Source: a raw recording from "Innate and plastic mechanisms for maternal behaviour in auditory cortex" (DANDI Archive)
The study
Isolated mouse pups emit ultrasonic distress calls, and virgin females can learn to retrieve pups while co-housed with a mother and litter. The authors imaged calcium in excitatory or inhibitory auditory cortex neurons of female mice during pure tones, recorded pup calls and calls morphed in tempo, to ask how much sensitivity to calls is innate and how pup experience and oxytocin shape it.

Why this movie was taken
It is one of many recordings, not chosen for what it shows. EV27 (C57BL/6) is a pup-experienced, co-housed virgin; left auditory cortex, in vivo two-photon imaging of a calcium indicator (type not stored) in excitatory neurons. A cell brightens as calcium rises with firing. Pup calls with changed inter-syllable intervals were played, but sound times are not stored, so no change can be tied to a given call. One grey panel; 232 frames about 0.26 s apart (0 to 59.14 s of clip time), from the last part (raw frames 587-820) of an 820-frame recording. Running mean of 3 frames (0.8 s), light smoothing, fixed contrast with gamma 0.7, enlarged 1.5-fold. No motion or bleaching correction; scale unknown; picture may be rotated or mirrored.

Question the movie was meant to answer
Do excitatory neurons in the field change in brightness while tempo-morphed pup calls are played, and if so which, when and for how long?

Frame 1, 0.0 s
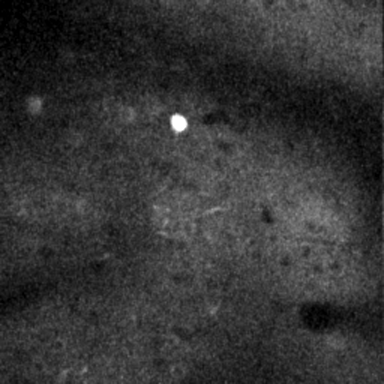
The auditory cortex of a pup-experienced virgin female is being filmed while she hears pup calls whose syllable spacing has been altered. Its excitatory neurons receive sound-driven input from thalamus and neighbouring cortex. When they spike, voltage-gated channels admit calcium, which binds the indicator, and the cell brightens within a fraction of a second, then dims over about a second or more as calcium is cleared. In other work auditory cortical neurons often respond sparsely, so few cells may answer any one call; the experiment asks how tightly those that do are tuned to call tempo.

At this moment most excitatory cell bodies look quiet: they barely stand out from the diffuse neuropil, the mesh of labelled dendrites and axons, of which a few short processes are resolved. One compact soma is far brighter than everything else. It may be firing strongly, but heavy indicator expression or calcium overload in an unhealthy cell would look the same, and its display is saturated, so only its later behaviour can help decide. A fainter round cell lies well to its side. The broad dark bands are probably shadows of surface blood vessels, and the small dark spots probably unlabelled cell bodies or vessels cut across.

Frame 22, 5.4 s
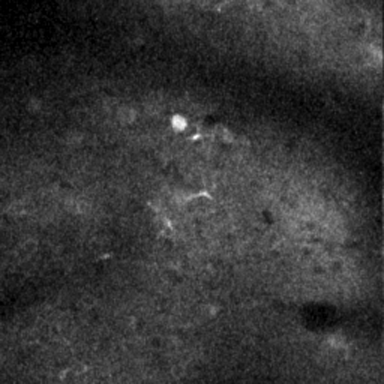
The very bright neuron is probably recovering from a burst of firing: its soma dims from saturation over about five seconds while staying in place, as expected when calcium is pumped out and buffered after spiking slows. This weakens the idea of fixed calcium overload, though heavy expression may still add to its brightness. The fainter round cell to its side also fades, mostly within the first three seconds. A mid-field soma brightens weakly for about a second, peaking near 2.8 s, so at least one other cell is probably taking up calcium too.

Between 4.6 and 5.4 s, thin processes light up almost together: a short segment beside the bright soma, a curved branch deeper in the field and another fragment nearby. They are probably dendrites taking in calcium through synaptic receptors and voltage-gated channels, perhaps as back-propagating spikes invade them. The parent cells are not identifiable. The neuropil and its dark, unlabelled gaps keep the same pattern as the processes appear, which favours calcium entry. It does not prove it, because in other work a depth shift of a few micrometres can change very thin structures while hardly altering somata (PMC7318612). Most somata remain quiet.

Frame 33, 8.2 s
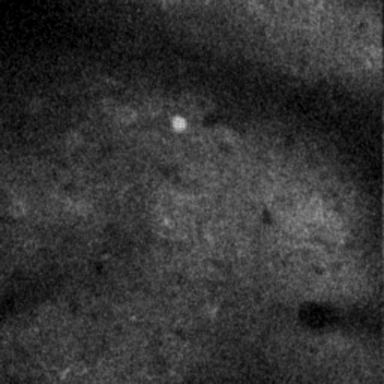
The thin processes that lit up together are returning to rest, probably because pumps and exchangers are clearing calcium after a brief entry. The curved branch and the segment beside the bright soma dim in place, losing most of their signal by about 6.7 s and nearly merging with the neuropil by 7.2 to 7.7 s. This decay fits a dendritic calcium transient. The third fragment breaks up sooner, by 5.9 s, and leaves only a faint spot, so it may belong to another cell or a thinner branch that empties faster. The neuropil and its dark gaps show no matching change, so nothing here requires a shift in focal depth.

The bright neuron keeps dimming, but much more slowly than the processes, and remains the brightest cell. Eight seconds is long for clearance after a single burst, so continued low-rate firing, or abundant indicator that buffers calcium and slows its removal, probably sustains it. No other soma brightens clearly, so the parent cells of the processes probably lie outside this plane.

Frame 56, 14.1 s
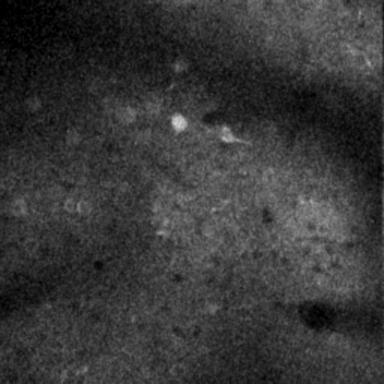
Different excitatory neurons appear to take up calcium at different moments, in a sparse and staggered pattern rather than as one population burst. From about 9 s, two faint cell bodies to one side of the bright neuron rise; the nearer fades within about two seconds, the farther over about three. A thin process across the broad vessel shadow lights at 11.3 s, dims by 12.0 s and flares again at 13.1 s, which suggests two separate calcium entries, probably in a dendrite. The curved branch seen at 5.4 s lights again near 12.3 s in the same place. A round cell within the shadow rises from 12.3 s and peaks at 13.1 s. By 14.1 s, the nearer of the two early cells brightens far more, revealing a tapering process, probably a dendrite sharing its spike-driven calcium.

The bright neuron dims until 11.8 s, gains roughly half again in brightness by 13.3 s and then sinks back slightly, so it has probably fired a small extra volley; this favours renewed activity over slow clearance alone. The neuropil and its dark gaps keep their pattern within the usual fluctuation, which favours calcium changes over a moving plane as the source of these cell-by-cell rises. No response can be assigned to a call.

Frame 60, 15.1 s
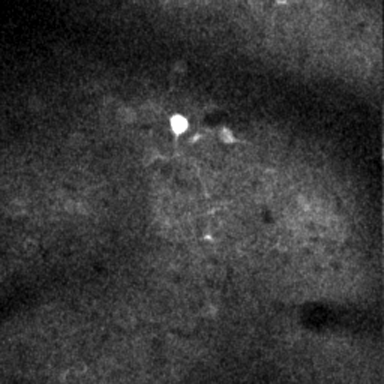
The bright neuron is probably firing a fresh burst, and calcium is rising in its dendrites as well as its soma. The soma brightens from 14.6 s and saturates by 14.8 to 15.1 s, a far faster rise than its earlier fall, as expected when channels admit calcium faster than pumps remove it. A stalk appears at its base and, by 15.1 s, seems to reach a faint side branch, probably because back-propagating spikes open dendritic calcium channels. This renewed rise argues further against fixed calcium overload.

Activity elsewhere is staggered: a deeper process brightens at 14.3 to 14.6 s and fades by 15.1 s, while a compact spot beyond it and the segment beside the bright soma strengthen from 14.8 s. The segment is the one that lit at 5.4 s, when the bright soma had no burst, so it may belong to another cell. The neighbouring tapered cell peaks at 14.6 s and stays bright, though its process weakens. The neuropil and its dark gaps show no change beyond their usual fluctuation, so a focal shift is not needed to explain these processes, but their parent cells remain uncertain.

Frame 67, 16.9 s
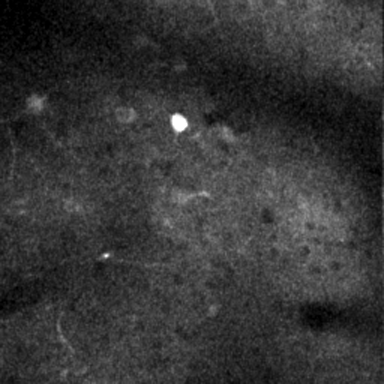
Several cells and dendrites are probably taking calcium transients in quick succession while the bright neuron's burst begins to subside. The compact spot fades from 15.4 s and is lost by 15.9 s, just as the curved branch in mid-field, the one lit at 5.4 and 12.3 s, returns with a diffuse patch at its side and peaks around 16 s. From 16.4 s a different spot with a long, thin process and a distant curved process appear. The faint round cell that dimmed in the first seconds brightens steeply from 16.6 s, probably a new burst. The neuropil texture changes little through this turnover, so calcium entry is the better reading for most of it. A soma beside the bright neuron does sharpen into a ring, as expected when indicator is excluded from the nucleus, so a small focal change may add to it.

The bright neuron stays saturated at its centre, but the saturated area shrinks from 15.4 s and its stalk nearly disappears, so calcium is already falling. The side branch I linked to that stalk widens into a soma-like patch at 15.4 to 15.6 s before fading, so it may belong to another cell.

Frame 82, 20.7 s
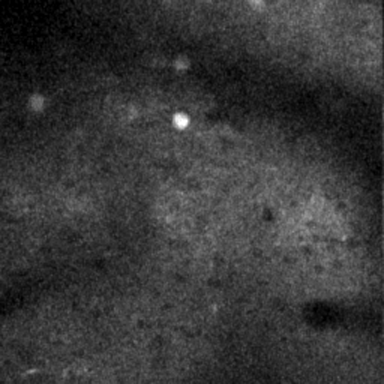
The bright neuron is clearing calcium after its burst. Saturation hides the top of the signal, but the saturated area has shrunk steadily since 15.4 s and is about a quarter of its peak by 20.0 s, as expected once spiking slows and pumps and exchangers remove calcium. At 20.2 to 20.5 s the tissue slips slightly sideways, which may account for part of the soma's drop just then and for the blurring of the ring-shaped soma beside it.

Other cells take a turn. The soma in the vessel shadow, the one seen at 13.1 s, rises again from about 18 s with a short process beside it, peaks near 18.7 s and is fading by 20.7 s. A cell at the field's edge appears at 18.9 s, peaks near 19.5 s and then dims. The round cell farther out peaks around 18.2 s and fades over several seconds. These fast rises, slower falls and different peak times fit separate calcium transients, and the neuropil holds steady until the sideways slip, so a common focal shift is unlikely. Overlapping rises could still reflect shared input.

The curved process fades first, then the mid-field structure and the compact spot with its long process, nearly gone by 19.5 s, probably through calcium clearance.

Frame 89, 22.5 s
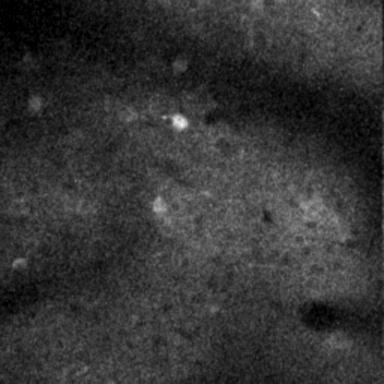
A different set of neurons and processes is probably taking up calcium while the bright neuron keeps clearing its own. Little changes until about 21.5 s. By 22.0 s a mid-field soma, the one that flickered near 2.8 s, a short process near it, a spot trailing a thin straight process, and a short segment beside the bright soma have all appeared. The mid-field soma brightens in about half a second, peaks near 22.3 s and then starts to fall, the shape of a calcium transient. The field slips slightly sideways from about 22.3 s, after these rises have begun, and the neuropil texture changes no more than usual, so a change of depth is not clearly needed.

A cell near the far vessel shadow emerges earlier, by 21.2 s, and sharpens into a crescent, as when the plane cuts indicator-filled cytoplasm around a nucleus. The straight process is almost gone by 22.5 s.

The bright neuron dims gradually, consistent with continued clearance. The segment now touching it lies on the opposite side from the one lit at 5.4 and 15.1 s, so it is a different process and says nothing against calcium entry there.

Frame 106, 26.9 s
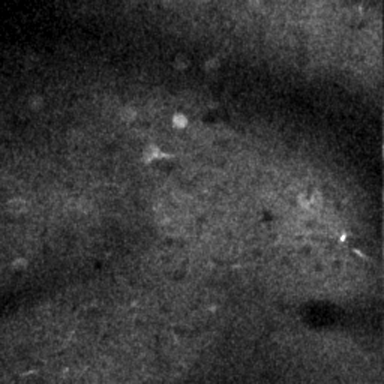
Two other neurons come up while the bright neuron's calcium falls to a low level. In the vessel shadow, a soma with a long process rises from 25.3 s, stands out at 26.1 s and is fading by 26.9 s. A tapered, branching cell near the bright neuron emerges at 26.1 s and strengthens by 26.6 to 26.9 s; it lies where a soma-like patch lit at 15.4 s, so it is probably the same cell active again. Its soma and process brighten together, as expected if spikes admit calcium into both, and its neighbours do not rise with it. A very bright spot and an aligned segment also appear by 26.9 s near the far vessel shadow, perhaps one active dendrite crossing the plane obliquely. The neuropil keeps its texture throughout, so calcium transients explain these rises better than focal drift.

The bright neuron dims slowly without a new burst, and its side segment is gone by 23.3 s. Its soma is evenly filled rather than ring-shaped; in other work, indicator that fills the nucleus marks long or heavy expression and weaker responses (PMC9699699), though a cut through the soma's cap would look similar. The mid-field soma fades by 25.3 s.

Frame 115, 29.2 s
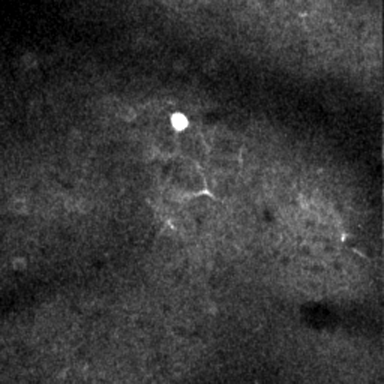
The bright neuron has probably fired another burst, its third in this clip. Its soma climbs modestly between 26.6 and 28.2 s, probably from a few spikes, then jumps from 28.7 s to saturation by 29.2 s, a jump no other soma matches, as expected when spikes open calcium channels. This return from a partly cleared state again argues against fixed calcium overload.

In the same half-second a forked process and several thin branches light up beneath it, with only a trace of the fork at 28.7 s. They may be its dendrites, filled with calcium by back-propagating spikes. However, gaps remain between them and the soma, and the fork lies exactly where the curved branch lit at 5.4 and 12.3 s without a matching burst, so another cell may own it. A process across the vessel shadow also appears. The neuropil and its dark gaps hold their pattern as these processes emerge, so a focal shift is not needed to expose them.

Earlier, the tapered cell fades from 27.1 to 28.2 s while the bright soma does not, consistent with clearance after brief firing. The segment near the far vessel peaks around 27.6 s, then dims; its neighbouring spot weakens by 29.2 s.

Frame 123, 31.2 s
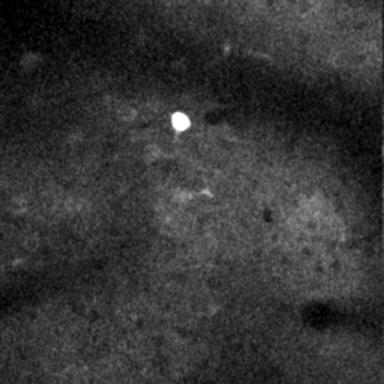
The bright neuron's calcium stays high after its third burst, and its dendrite can now be traced further. Its soma remains saturated and looks widest around 30.0 to 30.2 s. A stalk strengthens at its base and by 30.2 to 30.5 s runs into a curved process heading toward the fork, closing much of the gap I noted earlier; by 31.0 s only the stalk remains. The fork peaks between 29.4 and 30.0 s and the stalk only at 30.2 to 30.5 s. A back-propagating spike would travel outward within milliseconds, so this slow, reversed order is not conduction from the soma. Since the neuropil texture does not change, separate cells with their own calcium transients are at least as likely as a tilted dendrite crossing a moving plane.

The fork may well belong to another cell, because its sideways arm meets a soma-like patch; both fade in place. The separate patch beside the stalk brightens until about 30.2 s, then dims; it is the tapered cell that lit at 26.6 s, so that neighbour is probably active again.

The spot near the far vessel and its aligned segment fade, while a new spot and thin process emerge at the vessel shadow by 31.0 s, probably another staggered dendritic transient.

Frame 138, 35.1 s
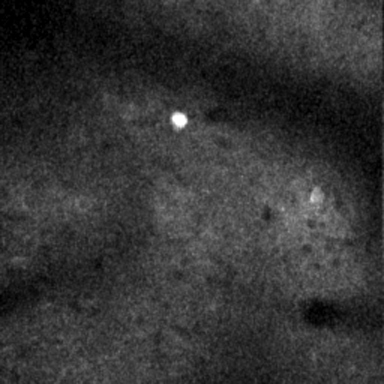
The bright neuron is probably clearing calcium after its third burst: its soma stays saturated at the centre, but the saturated area shrinks gradually from 31.2 to 35.1 s. Its stalk is lost by 32.5 s, and the fork and the process at the vessel shadow also fade by then or shortly after, probably through clearance. The tapered neighbour beside the stalk dims, brightens once more around 33.0 s and then fades.

Around 33.0 to 33.3 s, many short processes appear together along one margin of the field and nearly all vanish by 33.8 s. Earlier dendritic signals faded more slowly, and the field slips sideways at the same moment, so a brief jolt of the tissue, perhaps from the animal moving, explains this better than shared firing. The neighbour's return may be part of it.

A tapered cell on the far side of the field begins to emerge at 33.3 s and by 34.3 s shows a triangular soma with a thin process, a shape typical of pyramidal neurons. Its soma remains at 35.1 s, although the process fades. It may be active, but a new dark gap near the bright neuron persists from 33.8 s, so a lasting shift in plane may simply have exposed it.

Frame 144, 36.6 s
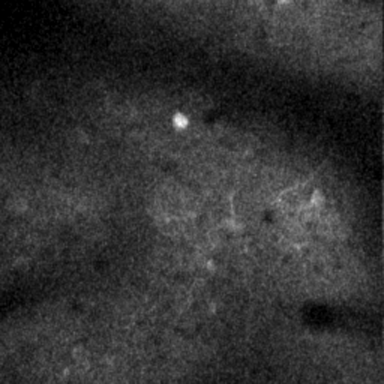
The imaged plane is probably moving into a different layer of neurons and dendrites while the bright neuron's calcium continues to fall. Its soma loses saturation between 35.6 and 36.1 s, quicker than the gradual shrinkage before, so focal loss probably adds to clearance after the third burst.

The triangular, pyramidal-like cell brightens slightly and shows a small lobe at its base by 35.8 s, then dims and blurs by 36.6 s. As it fades, a curved process beside it emerges at 36.4 s and extends toward the vessel shadow, without clearly joining its soma. In mid-field, a diffuse soma-like patch and a thin straight process appear together from 36.1 s and strengthen, probably a cell and its dendrite. A compact spot farther out peaks around 36.1 s.

Several small dark gaps near the triangular cell and the bright neuron fade meanwhile, which favours drift. The new cell and processes may also carry spike-driven calcium, but their appearance alone cannot show firing.

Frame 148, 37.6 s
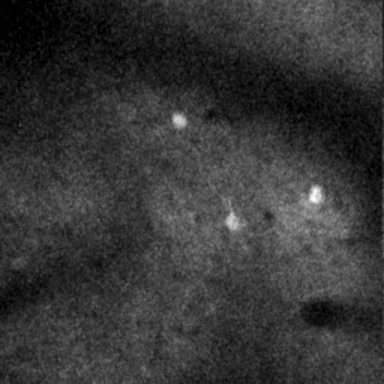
The focal plane is probably sliding from the dendrites of two pyramidal-like neurons into their cell bodies, and one or both may also be firing. In mid-field, the diffuse patch and straight process now prove to be one cell. Its process can be followed farthest at 36.9 to 37.1 s, then loses its outer part first while the soma becomes compact and bright. Spike-driven calcium alone should brighten soma and dendrite together, so this opposite change favours a moving plane.

The triangular cell reverses its fading and by 37.6 s is rounder, saturated and brighter than the long-dominant neuron. Its own thin process, visible from 36.9 to 37.4 s, also fades, and differs from the curved process, which therefore probably belongs to another cell. A calcium rise may add to its large gain, but synchrony with the mid-field cell could reflect shared movement rather than shared input.

The bright neuron keeps dimming, through clearance, focal loss or both.

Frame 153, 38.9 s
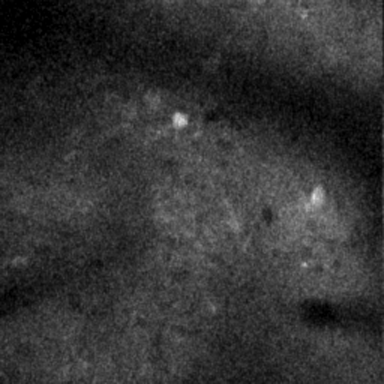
The focal plane is probably sliding back out of the two pyramidal-like cell bodies, reversing the last shift. The mid-field soma fades from 37.9 s and is little more than a faint streak by 38.9 s, while its process stays visible until about 38.7 s. Calcium clearance alone should not empty the soma before its dendrite, so the plane has probably returned toward the dendrite. Dark gaps near both cells sharpen from 38.1 s, supporting this.

The triangular cell peaks around 37.9 to 38.1 s, then loses saturation and narrows, with a lobe persisting at its base. It dims later than the mid-field cell, perhaps because it lies at a different depth or was recently active. The reversal weakens the idea that shared firing drove their joint rise.

The long-dominant neuron stops dimming and looks slightly wider by 38.9 s, while a patch beside it emerges; renewed firing is unproven. A spot across the vessel shadow, with a faint process, appears by 37.9 s and fades after 38.4 s; another emerges near the far vessel from 38.7 s.

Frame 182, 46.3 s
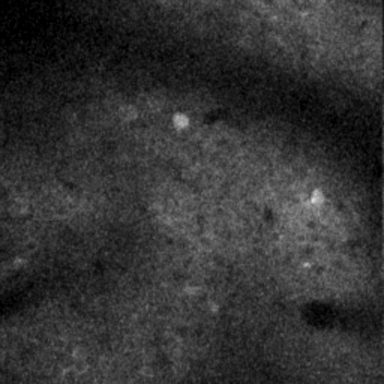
Two new excitatory neurons probably take a turn at firing, while the long-dominant neuron declines slowly without another burst. Toward the field margin beyond the vessel shadow, a ring-shaped soma is present by 40.2 s, bright at 42.5 to 43.3 s, dims until 44.3 s, recovers to at least the same level at 45.3 s and is almost lost by 46.3 s. Its dark centre fits indicator kept out of the nucleus. The dip and recovery could be two calcium entries, or the plane moving out of the cell and back. A second ring-shaped soma, beside the dark gap in mid-field, appears from 40.2 s, peaks at 40.7 to 41.0 s and fades by about 42.5 s. That fast rise and slower fall is the shape of a calcium transient, and the first cell does not follow it. The tissue is still settling after the earlier shift, so exposure by the plane may contribute to both.

The triangular cell brightens again and shows a thin process by 40.5 to 41.5 s, gone by 42.5 s. At 45.1 s a sideways branch and a neighbouring patch appear, then fade. Because different processes appear in turn, the plane may be sampling different parts of its arbor, perhaps with added firing. The spot near the far vessel is brightest around 42.2 to 43.8 s but weakens as those branches appear, which argues against a shared calcium rise.

The dominant neuron's slow fall gives no support for renewed firing at 38.9 s.

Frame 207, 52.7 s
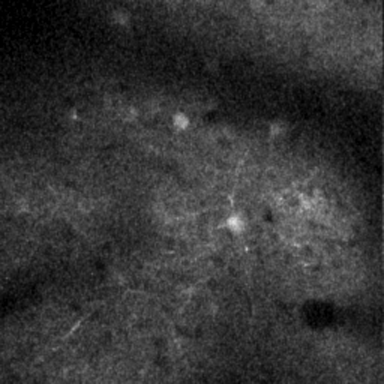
A mid-field excitatory neuron has probably started firing, filling soma and dendrites with calcium. It rises from about 49.9 s and by 50.7 s shows a long, thin dendrite and shorter branches around the soma, as in a pyramidal neuron. It peaks near 51.2 s; at 51.7 s the dendrites nearly vanish while the soma stays compact, dimming slightly by 52.0 s; by 52.7 s the soma is brighter and the long dendrite is back. The dark gap beside it barely changes, which favours a real calcium rise, probably renewed by a second burst. Fine processes elsewhere also come and go, and the neuropil pattern dips slightly near 51 s, so a small movement may add to the first appearance.

Other cells are active earlier. The curved, forked branch lights again at 46.6 to 47.9 s while the long-dominant neuron stays dim, so that neuron's bursts do not drive it. In the vessel shadow, the soma with a long process that stood out at 26.1 s returns at 48.4 s and then fades. A soma at the shadow's edge also rises from about 48 s and persists. These are probably calcium transients. The triangular cell breaks into patches from 47.4 s and loses its distinct soma by 49.7 s, probably through clearance, perhaps with a remaining change of plane. The long-dominant neuron keeps sinking slowly and does not join the new cell.

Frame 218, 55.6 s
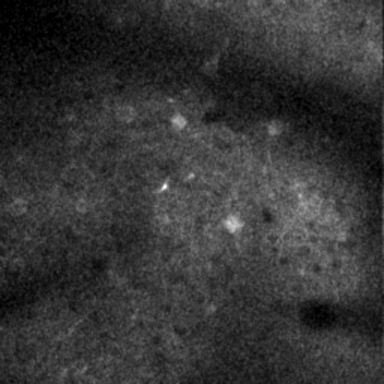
The mid-field neuron has probably finished its burst and is clearing calcium. Its long dendrite is clearest at 53.3 s and its soma brightest around 53.5 to 53.8 s; the dendrite is then almost lost by 54.5 s, while the soma dims only gradually to 55.6 s. Thin dendrites have more membrane per volume, so pumps and exchangers can empty them sooner than the soma. However, a plane leaving the dendrite would give the same order, and the soma's more lobed outline by 55.6 s suggests some focal change.

From 55.0 s, a compact spot with a short tapering process appears and brightens, joined by a smaller spot nearby and a faint process in the vessel shadow. A soma at the shadow's edge that had faded also returns. The field slips slightly sideways just before, at about 54.3 to 54.8 s, but the neuropil texture shows no unusual change. A small movement may help expose these structures, yet fresh calcium entry is at least as likely for the spot and the returning soma. The long-dominant neuron shows no burst.

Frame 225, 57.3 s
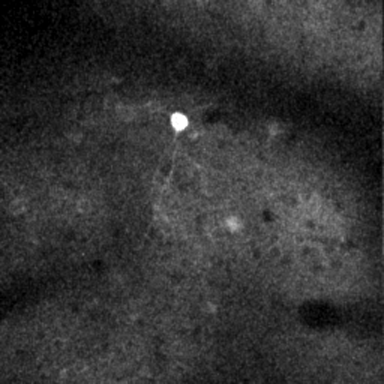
The long-dominant neuron is probably firing its fourth burst, after many seconds of low, slowly falling signal. Its soma holds steady until 56.3 s, brightens by 56.8 s and saturates by 57.1 to 57.3 s, the same fast rise as before. A thin process follows at its base, faint at 57.1 s and clear by 57.3 s. It runs unbroken from the soma well into mid-field, so it is almost certainly this cell's own dendrite, probably loaded with calcium by back-propagating spikes. Faint lateral processes appear too, but the mid-field fork stays dark, which further suggests that the fork belongs to another cell.

The burst is not shared: the mid-field neuron keeps dimming, as in continued clearance, and the soma at the shadow's edge does not rise. The neuropil and its dark gaps barely change, so drift alone cannot explain this jump.

Three compact spots peak in turn and fade. The last, around 56.1 to 56.3 s, is the segment beside the bursting soma that also lit at 5.4 and 15.1 s, so these are probably processes with their own brief calcium entries. At 57.1 s the bursting soma's rim slightly outshines its centre. That could mean calcium reaches the nucleus after the cytoplasm, and does not by itself show that the nucleus lacks indicator.

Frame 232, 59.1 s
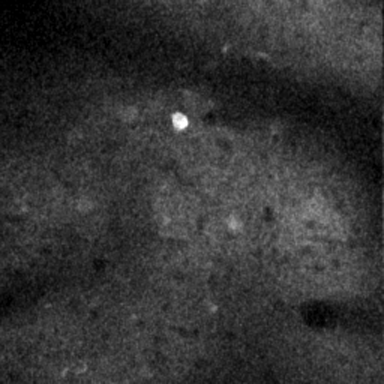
The long-dominant neuron's fourth burst is probably already over, and its calcium is being cleared. Its soma is brightest near 57.6 s, then the saturated area shrinks from 57.9 s onward. By 58.9 s it is about as small as it was five seconds after the second burst's peak, so this burst was probably weaker or shorter. At 57.6 s its dendrite is clearly branched: one arm runs straight into mid-field and a second diverges toward the mid-field neuron, as in a pyramidal cell's dendritic tree. Both weaken after 57.9 s and are reduced to a short stub by 58.4 s, ahead of the soma. Faster clearance in thin dendrites would give that order.

The neuropil pattern stays stable as the dendrite fades, which favours clearance over a moving plane. A thin dark line, perhaps a capillary, shows again as the dendrite fades; it lay there earlier in the movie, so it is uncovered rather than newly arrived. A faint arching process appears beside the soma, and a spot and short segment appear across the vessel shadow, in the place where they lit at 31.2 s. By 59.1 s the soma's centre is no duller than its rim, so I cannot conclude that indicator is kept out of its nucleus. The mid-field neuron dims slightly and does not join in.

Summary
Auditory cortical excitatory neurons admit calcium when they spike, and slower pumping and buffering return it to rest, so bursts rise quickly and fade slowly. One neuron dominates this movie. It is saturated at 0 s and dims, then brightens again at 14.6 to 15.1 s, by 29.2 s and at 56.8 to 57.3 s, probably from repeated bursts, with smaller rises just before the second and third. It fades to about two thirds of its peak in 2.6 and 3.1 s after the second and third bursts but 1.5 s after the fourth. Between 39 and 56 s it sinks slowly by about 40% without a burst. At 57.3 to 57.6 s its branched dendrite fills too.

Other cells take turns rather than firing together. Somata in the vessel shadow, at its edge and at the field margins rise in under a second or so and fade over seconds. A curved branch in mid-field lights at 5.4, 12.3, 16, 30 and 47 s in the same place and stays dark in the fourth burst, so it probably belongs to another cell. A triangular cell peaks near 37.9 s. A mid-field cell appears at 36 to 38.9 s, and a soma in the same place, probably the same cell, returns at 50.7 s with dendrites and lasts to the end. Neuropil texture changes strongly only at about 36 to 39 s, so tissue movement through the focal plane is clear there, but is not shown to cause most other appearances. Very thin processes could still be affected by shifts too small to see.

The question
Partly. Some excitatory neurons do change brightness. The clearest is the dominant neuron: it is saturated at 0, 16.9 and 31.2 s, much dimmer at 38.9 s, and rises from 56.3 to 57.3 s without matching changes in its neighbours. Also probable are the mid-field cell (50 to 59 s), the round cell (16.6 s onward), the vessel-shadow soma (13 and 18.7 s), the tapered cells (14.6 and 26.6 s) and a mid-field soma (22.3 s), because the neuropil stays stable as they rise. The triangular cell (34 to 45 s) and two ring-shaped somata (40 to 43 s and 40 to 46 s) are less certain, because they overlap or follow the movement. Most somata show no clear response. The movie cannot say whether any rise was evoked by calls, or by which tempo, because sound times are missing and spontaneous firing looks the same.

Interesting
1. The dominant neuron's visible burst onsets are about 14 and 28 s apart, with no burst near 43 s. This could mean locking to a repeated stimulus with one failure, or chance. Confidence is low: with pitch-shifted calls in another recording of this field, the same neuron bursts about 19 and 16 s apart, which argues against a fixed internal rhythm. In trained mice, a sparse set of auditory cortex neurons fires prolonged bursts to the learned sound (PMC7459331); whether this cell is of that kind is a guess. Align all 820 frames with recovered stimulus times and compare with silent periods.

2. The same short segment beside the dominant soma lights at 5.4, 15.1 and 56.2 s, and the same spot and segment across the vessel shadow appear about two seconds into the third and fourth bursts (31.2 and 59.1 s). Shared input might link some of these to its firing, or the timing may be chance, since the segment also lights without a burst. Confidence is low. Trace these processes in a depth stack and record more bursts, with locomotion, pupil size and a calcium-independent label to measure depth.

3. Its calcium stays elevated between bursts, which could reflect sustained firing, slow clearance by abundant indicator, or poor health. Its soma is evenly filled, or brighter at the centre, between bursts, so indicator inside the nucleus is possible; a cut through the soma's cap would look the same. The elevation itself is fairly sure, its cause unsure. Combine targeted electrical recording with imaging over days, plus a nuclear marker.

